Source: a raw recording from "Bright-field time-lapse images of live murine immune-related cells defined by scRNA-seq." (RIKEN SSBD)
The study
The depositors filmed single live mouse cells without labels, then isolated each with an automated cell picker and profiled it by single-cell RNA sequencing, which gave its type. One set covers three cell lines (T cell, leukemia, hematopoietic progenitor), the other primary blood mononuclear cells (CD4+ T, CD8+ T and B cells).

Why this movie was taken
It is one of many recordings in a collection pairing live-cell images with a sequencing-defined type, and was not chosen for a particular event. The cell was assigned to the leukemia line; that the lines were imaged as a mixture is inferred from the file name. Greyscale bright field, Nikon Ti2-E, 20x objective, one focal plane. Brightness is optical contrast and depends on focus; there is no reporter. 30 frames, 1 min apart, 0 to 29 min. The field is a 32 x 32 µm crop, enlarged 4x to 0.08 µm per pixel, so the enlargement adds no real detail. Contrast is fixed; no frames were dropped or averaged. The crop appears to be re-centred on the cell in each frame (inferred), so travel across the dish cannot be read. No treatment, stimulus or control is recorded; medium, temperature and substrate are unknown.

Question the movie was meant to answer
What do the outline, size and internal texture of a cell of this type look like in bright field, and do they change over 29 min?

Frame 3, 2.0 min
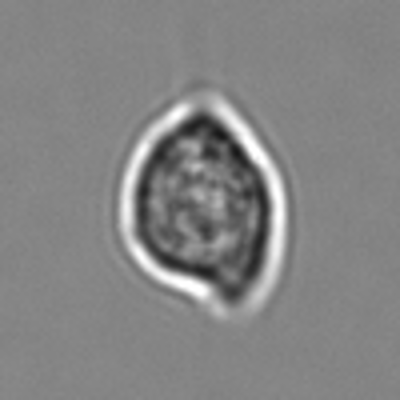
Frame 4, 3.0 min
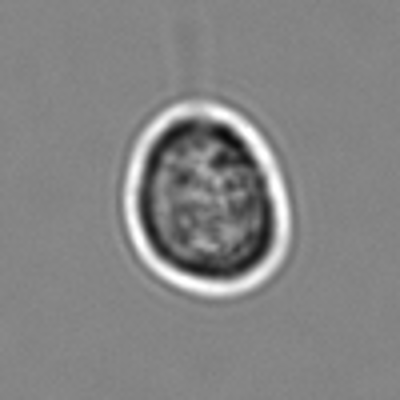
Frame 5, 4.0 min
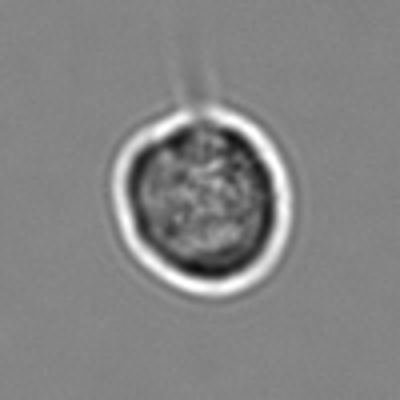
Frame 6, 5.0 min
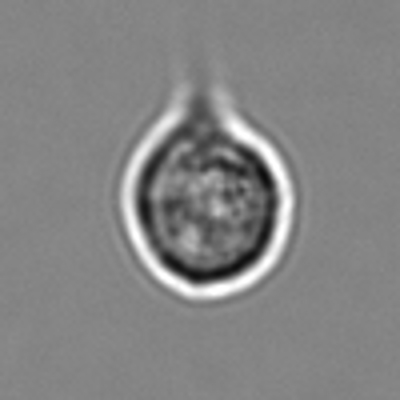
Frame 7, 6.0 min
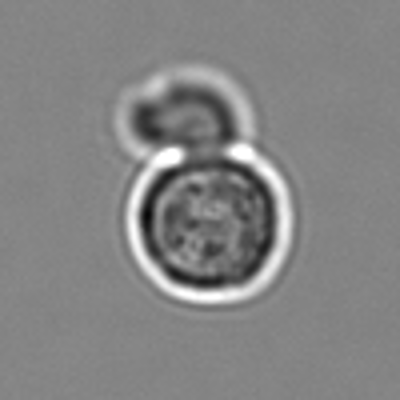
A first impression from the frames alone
The teardrop followed by a crumpled cap looks like an anchored, stretched tether that lets go and recoils. Seen: the strip stays straight and points in about the same direction at 2-5 min, reaching the crop edge at 3 min. The body is drawn into a teardrop at 5 min. One minute later the strip is absent, the body is nearly circular, and a broad, notched two-lobed mass sits on the same pole through a narrow neck. At 7 min the mass is gone and no strip returns. Inference: a straight extension that deforms the body suggests tension held by a distant anchor, perhaps on the dish or another cell. Its sudden replacement by a short, folded lobe with a relaxed round body would fit detachment and recoil, then absorption. The notes offer contraction-driven filling or folding, but do not link the sequence to release of an attachment. Loss of an anchor could also help explain why later protrusions are weaker. A fresh bleb replacing a stalk that tilted away would give similar frames.

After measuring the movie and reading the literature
Cell jumps toward its stretched strand, not away
In one filmed leukemia cell, when a thin straight strand on its surface vanished the cell did not drift off but shifted about 10 micrometres in a minute along the strand's line; why it moved is untested, and a strand still held at its far end is the likeliest of several explanations.

What cannot be tested comes first. The strand's far end, its attachment and any force are never seen, the uncropped field is not available, and no second movie from this plate is listed. What follows is one event in one cell.

The first reader saw a straight strip on one pole at 2-5 min, a teardrop body, then a round body with a notched cap at 6 min, and suggested an anchored tether that let go. The frames bear out the sequence, though the strip is marginal far from the cell in frame 3 and its visible part recedes before the cap appears.

The grey background carries a weak fixed pattern that registers each crop to the next. All 29 registrations are unambiguous; frames from different movies do not match. The crop is re-centred, and re-centring hides travel rather than creating it.

The body first moves 6 um away from its protrusion, then is nearly still for two minutes. Between 5 and 6 min the silhouette shifts 9-10 um toward the strip, and smaller steps follow the same way. The motion lies within about 10 degrees of the strip axis in the three frames where a line could be fitted. Steps of 5 um or more occur in 1 of 29 intervals here and 0 of 116 in four other cells, including two leukemia cells. One of those buds heavily and never exceeds 4.1 um. Larger steps that an earlier circle fit gave in two of these movies were fit errors.

The reader predicted a jump or free drift at that minute. A jump occurs, but toward the strip, and the cell then slows. Failure of a distal anchor should do the opposite, as in neutrophils whose tethers break (PMC4928115). The likeliest reading, inferred, is that a part of the strand out of view stayed held and shortened. Against it, the cell ends about 5 um past the old bud tip, which suits a protrusion-led step as well. A push by the medium or a stage shift also remains, since the pattern is probably fixed to the camera; it would have to match the strip's line and the minute of the shape change by chance.

Body movement by contraction linked to filopodia and rounded cells guided by retraction fibres are known. What is left is a fast single example in a rounded leukemia cell. The uncropped plate-1 field would settle it: neighbours should stay put between 5 and 6 min, and the strand's far end should be visible.

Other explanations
1. Protrusion-led or bleb-led step, a fresh protrusion at the same pole with the body following (about 28%). For: buds recur at this pole at 8-10 min and the cell passes the old tip by about 5 um. Against: 9-10 um in one minute, then slowing, is quick for an unconfined rounded cell (established knowledge; PMC9337749 links bleb migration to confinement); budding in plate7_4 gives at most 4.1 um, though that is one cell.

2. Push by the medium, or stage shift, coinciding by chance (about 19%). For: camera-fixed pattern likely; no second plate-1 movie is listed. Against: aligned with the strip, same minute as the shape change, and decaying over several frames rather than one offset; no step of 5 um or more in 116 intervals of four other movies, all on other plates.

3. Distal release and recoil as first written (about 5%). Predicts a jump away or free drift. Seen: a jump toward the strip, then a median near 1 um per minute.

4. Focus, tilt or cropping artefact (about 3%). May explain the fading; cannot give a 28 px shift of the background pattern.

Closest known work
Nearest: PMC4928115 (opened): mouse neutrophils rolling under shear have load-bearing tethers; breaking one causes a forward microjump. Same: straight tether, sudden jump. Differs: flow, P-selectin, and the jump is away from the broken tether, the opposite of here.

PMC2910478 (opened): B16F1 melanoma filopodia link protrusion to contraction; nucleus drawn toward filopodial bases at 0.8-1.9 um/min; retraction alone can move the body. Same: contraction-linked body movement. Differs: spread adherent cells, slower.

PMC7614879 (opened): rounded mitotic cells held by retraction fibres attached at their tips; daughters respread along them. Differs: epithelial, mitotic, no fast reel-in.

PMC9878504 (opened): KG1a leukemia cells form tethers and slings on E-selectin cells under flow. Differs: flow-drawn.

PMC9337749 (opened): review of bleb migration, low adhesion and confinement; bears on rival 1.

PMC6689027 and PMC7010256 (abstracts only): myosin-IIA-dependent filopodial adhesion; polarised CLL cells.

Left as new: one example of a fast return along a strand in a rounded leukemia cell with no recorded flow. The mechanism is not new.

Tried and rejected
- Distal release with free drift: wrong direction.
- Shape change alone: all 29 intervals of plate7_4 rechecked; maximum 4.1 um. My earlier 'under about 3 um' came from eight frames and is corrected.
- Apparent steps of 5-10 um in the strip-less leukemia cell plate11_12 (inscribed circle) would have counted against the claim. They were fit errors in a thin-rimmed cell: crop-only maximum 1.8 um, silhouette maximum 1.5 um at threshold 10 and 3.3 um at threshold 25, where segmentation degrades. The 4-6 um steps in plate7_4 were fit errors too.
- Registration chance match: cross-movie nulls fail.
- Sub-pixel residuals to decide dish-fixed or camera-fixed: equal to error, so stage motion is not ruled out.
- 'Step toward protrusion' test: rejected, because centre-fit error builds in a positive/negative pairing even in the round cell plate10_68.
- Strip-axis fit in frame 5: 39 degrees from one outlying row, not used.
- plate14_60: two touching cells, registration failed (ratio 1.1).
- Silhouette area at threshold 40 fails in frames 5 and 9 (open rim).
- Processing as cause: 4x enlargement adds no motion, the record says no averaging or dropped frames; re-centring hides travel rather than creating it.

